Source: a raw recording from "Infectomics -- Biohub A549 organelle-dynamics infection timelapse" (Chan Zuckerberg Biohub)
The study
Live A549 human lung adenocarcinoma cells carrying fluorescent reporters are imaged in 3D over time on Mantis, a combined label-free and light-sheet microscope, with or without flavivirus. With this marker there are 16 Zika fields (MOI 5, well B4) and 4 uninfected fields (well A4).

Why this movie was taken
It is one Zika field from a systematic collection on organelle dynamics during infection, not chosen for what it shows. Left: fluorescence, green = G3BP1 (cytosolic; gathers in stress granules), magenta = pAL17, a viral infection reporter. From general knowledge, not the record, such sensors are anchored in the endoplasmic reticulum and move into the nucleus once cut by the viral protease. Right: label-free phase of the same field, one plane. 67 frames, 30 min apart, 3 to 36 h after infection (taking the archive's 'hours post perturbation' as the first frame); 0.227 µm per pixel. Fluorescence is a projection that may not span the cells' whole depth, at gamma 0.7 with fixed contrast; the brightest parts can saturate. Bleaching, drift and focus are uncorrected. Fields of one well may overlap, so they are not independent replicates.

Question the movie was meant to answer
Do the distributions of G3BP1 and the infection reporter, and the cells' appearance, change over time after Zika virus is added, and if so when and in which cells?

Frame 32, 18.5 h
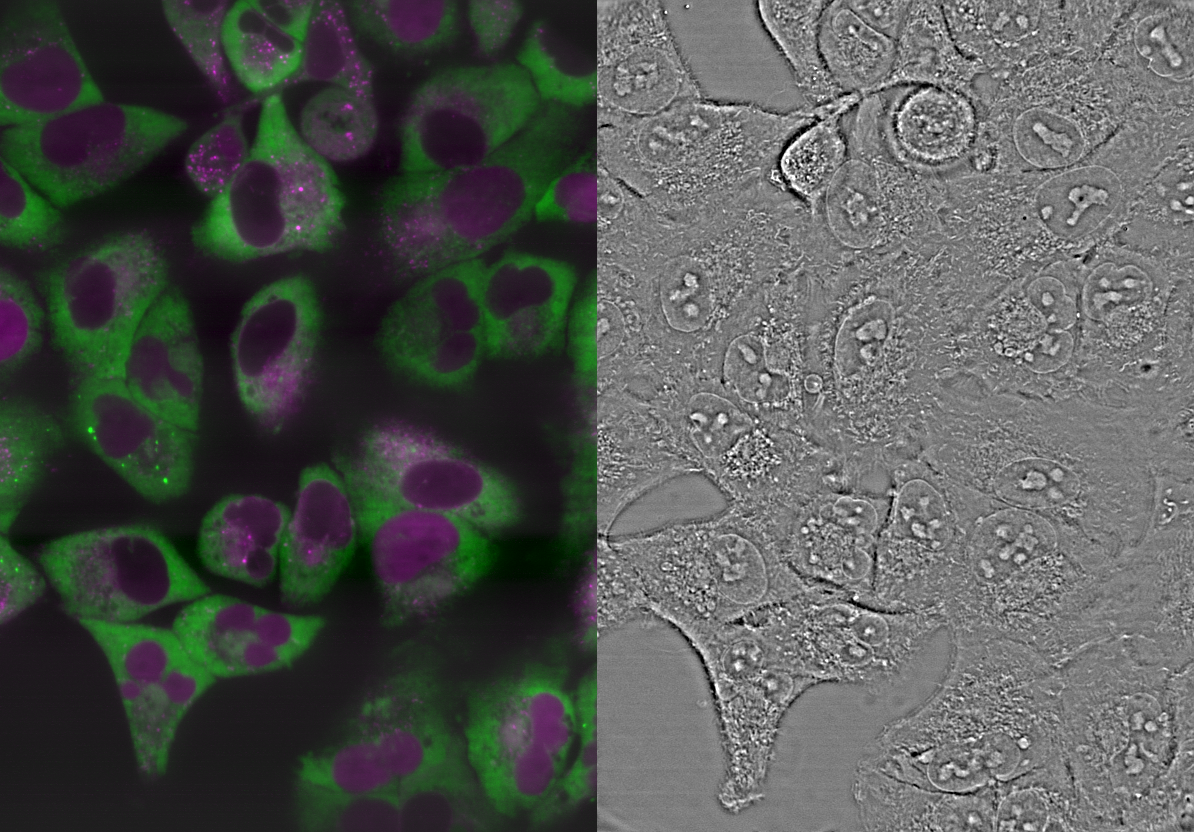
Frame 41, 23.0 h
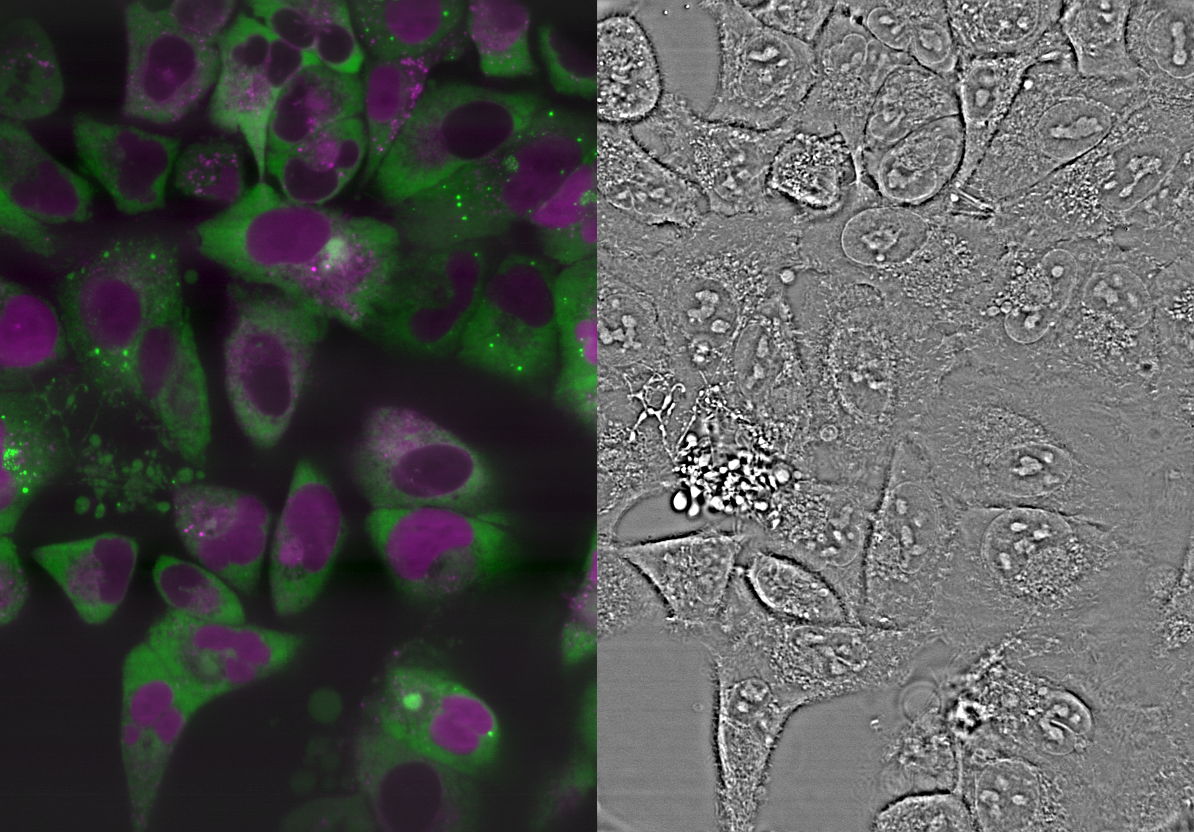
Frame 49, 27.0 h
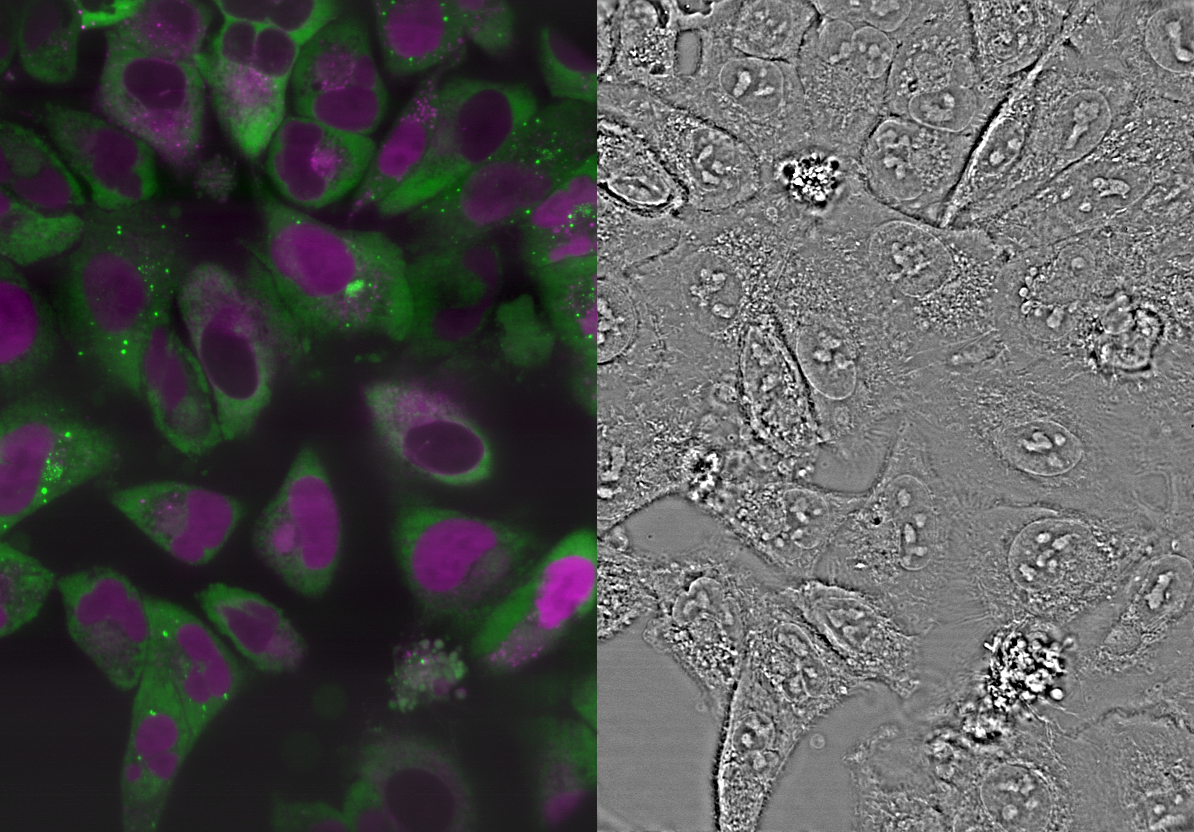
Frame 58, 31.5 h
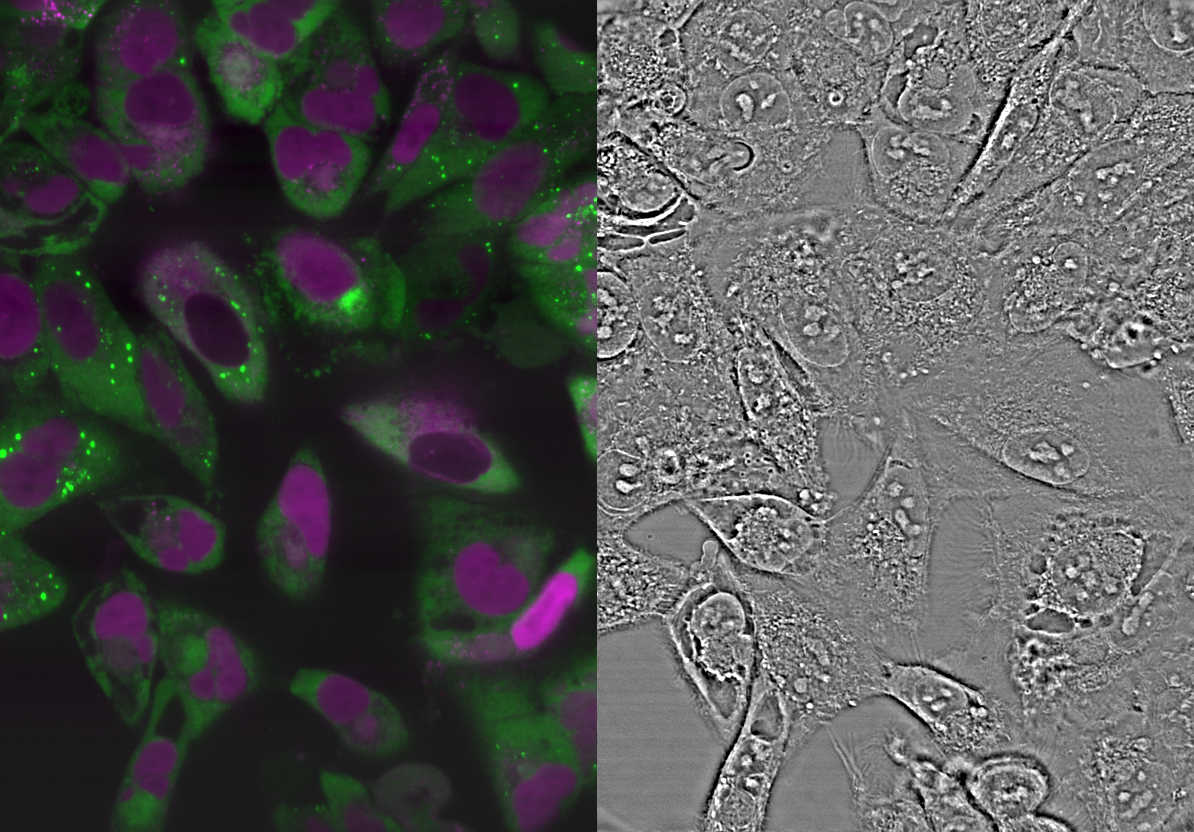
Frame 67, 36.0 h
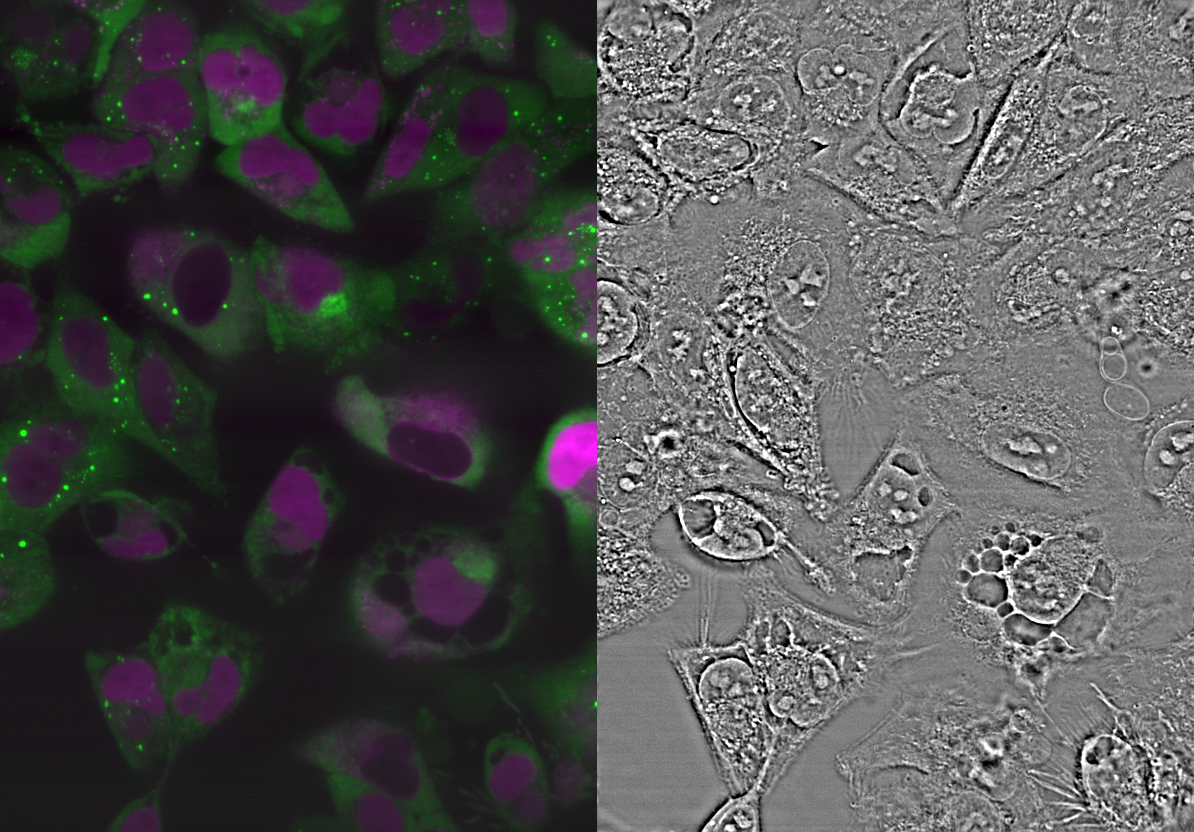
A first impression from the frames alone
Abrupt, lasting G3BP1 foci in a cell whose nucleus never gains pAL17. G3BP1 is smooth at 31 h and gathered into many foci, several hugging the nucleus, by 31.5 h. The foci are still present at 36 h, while the nucleus stays among the darkest in the field. Stress granules usually need stalled initiation, and here that is uncoupled from the protease reporter for 4.5 h. The cell could be infected with protease below detection, carry too little cleavable reporter, or be an uninfected bystander responding to neighbours. It does have visible cytoplasmic pAL17, which weakens the low-reporter explanation. A bystander or pre-protease stress response would be the most novel reading.

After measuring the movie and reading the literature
Stress-like granules in one reporter-silent cell
In a dish given Zika virus, one cell suddenly formed bright clumps of a stress-granule protein and kept them for at least 4.5 hours without any detectable signal that the viral protease had cut its infection sensor; whether it was infected is not known.

Tests that would decide the interpretation come first, because none could be run: viral RNA or NS3 in this cell, phospho-eIF2alpha, a translation readout, a second granule marker, PKR loss, and virus-cleared supernatant. Only 4 other Zika and 4 uninfected movies were offered; I opened 3 and 2. No calls remained to check automated hits singly or the unopened movies.

Zika makes its proteins as one chain that a viral protease cuts. The magenta reporter is thought to use that step: cutting frees it from the ER and it enters the nucleus. G3BP1 condenses when translation initiation stalls.

Seen, in 1 of the 2 cells named: G3BP1 was smooth at 31 h and in foci by 31.5 h. Foci contrast went from 0.35 to 2.41 between two frames, and foci persisted in 10 of 10 frames to the end. Nuclear pAL17 did not rise (0.053 to 0.041), and the nuclear/cytoplasmic ratio (0.57-0.84) stayed near uninfected medians. The reporter still drew an ER network and nuclear rim. The slender neighbour fails: its nucleus was already positive.

Could processing have made it? Spots elsewhere were steady (197 to 191) and the cell's G3BP1 level did not change, so focus, gain or bleed-through are unlikely. A depth-limited projection could hide some foci before frame 58, but hardly all of them throughout the cytoplasm. ER over the nucleus adds signal, so projection would not make a positive nucleus dark. Dimming could mask a small nuclear gain. The 30-min interval leaves the speed of onset unresolved.

Foci are a feature of the exposed fields: 45 of 86 high-ratio detections at frames 58 and 67 in three Zika fields, 0 of 65 detections in two uninfected fields. These repeat cells, come from one well each, and 12 of the 65 uninfected detections also exceed the ratio cut. The detector also gave 6 unverified hits in an uninfected movie at earlier frames.

Against a general rule: the 2 cells whose order I followed gained nuclear reporter before foci. The other dark-nucleus cell in this field made no foci. The dark-nucleus foci cell in B_4_001001 has almost no reporter.

Inferred, untested: RNA sensing in a poorly productive infection (40%); bystander response (25%), as in feline calicivirus (PMC8976915), though those granules fade faster; an uncut or non-imported reporter (15%); unrelated stress (15%); artefact (5%). What is left as new is one timed live sequence. It is a single-cell lead, not a population finding.

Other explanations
1) Bystander response to infected or dying neighbours, about 25%. For: visible reporter stays ER-localised; dead-cell remnant just above the cell; known for feline calicivirus (PMC8976915). Against: foci last at least 4.5 h, whereas paracrine granules disassemble faster than arsenite granules; the other dark-nucleus cell in the field has none; interferon-receptor loss does not change p-eIF2alpha in infected A549.
2) Infected, but the reporter is not cut or not imported, about 15%. For: reporter levels vary; the B_4_001001 cell has almost none (cytoplasm about 0.02 against a field median of about 0.09). Against: the focal cell's reporter is plentiful and ER-localised; low expression does not apply, but a cleavage or import defect was not tested.
3) Stress unrelated to virus (phototoxicity, chance), about 15%. For: one cell only. Against: 0 of 65 uninfected detections at frames 58 and 67. The detector did give 6 hits in uninfected A_4_000000 at earlier frames; inspected sheets of that movie showed no obvious foci, but those hits were not checked singly.
4) Imaging artefact, about 5%: spots elsewhere steady, G3BP1 level in the cell unchanged (0.170 to 0.171), foci spread through the cytoplasm for ten frames.

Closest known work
Nearest, PMC8976915 (opened, passages read): uninfected cells near feline-calicivirus-infected cells assemble G3BP1 foci, and virus-free supernatant induces them. Same: G3BP1 foci in a viral-marker-negative cell beside infected ones. Different: other virus, viral protein stained, faster disassembly. Left as new: only a timed live sequence of one Zika-exposed cell with a protease reporter in view.
PMC6613768 (opened, passages): Zika, Huh7, MOI 5, 24 h; 1-25% of infected cells have granules depending on marker; fixed, dsRNA-stained.
PMC5531678 (opened, passages): Zika, Vero; granules in 0% of infected and 0.61% of mock cells without added stress. This contrasts with the frequent foci here.
PMC10653888 (opened, passages): Zika, A549; PKR-dependent p-eIF2alpha peaking at 24 h; translation compared in bystanders. No granule data in the passages returned.
PMC9640912 (opened, passages): ER-anchored protease reporter moving to the nucleus in live dengue infection; no granules in the passages read. Similarity to pAL17 is inferred.
PMC7008361, PMC7307175 (abstracts only, not opened): RNase L-dependent bodies or granules, another possible identity.

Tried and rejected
Low reporter in the focal cell: rejected, clear ER network and nuclear rim. Slender cell as second example: rejected, nucleus positive. Five automated low-ratio foci hits at frames 58 and 67 in Zika fields: 2 are the focal cell, 1 is a background gap at (353,378), and 2 in B_4_002003 lie on a vacuolated, reporter-poor green cell. High-ratio hits were not vetted one by one.
At earlier frames the detector gave low-ratio hits in Zika fields (main frames 7 and 25; B_4_001001 frames 7 and 25) and in uninfected A_4_000000 (2 at frame 7, 2 at 25, 1 at 48), plus 1 high-ratio hit there at frame 7. So it has false or unverified positives. Raw spot totals at frames 58 and 67 were 29-71 per uninfected field against 144-212 per Zika field, so the background count is not zero.
Second B_4_001001 cell: nucleus magenta before foci, greyed later; not a dark-nucleus case. First segmentation leaked and was replaced, which still missed frames 48-50, 52 and most slender-cell frames. First population run timed out; loose threshold dropped.

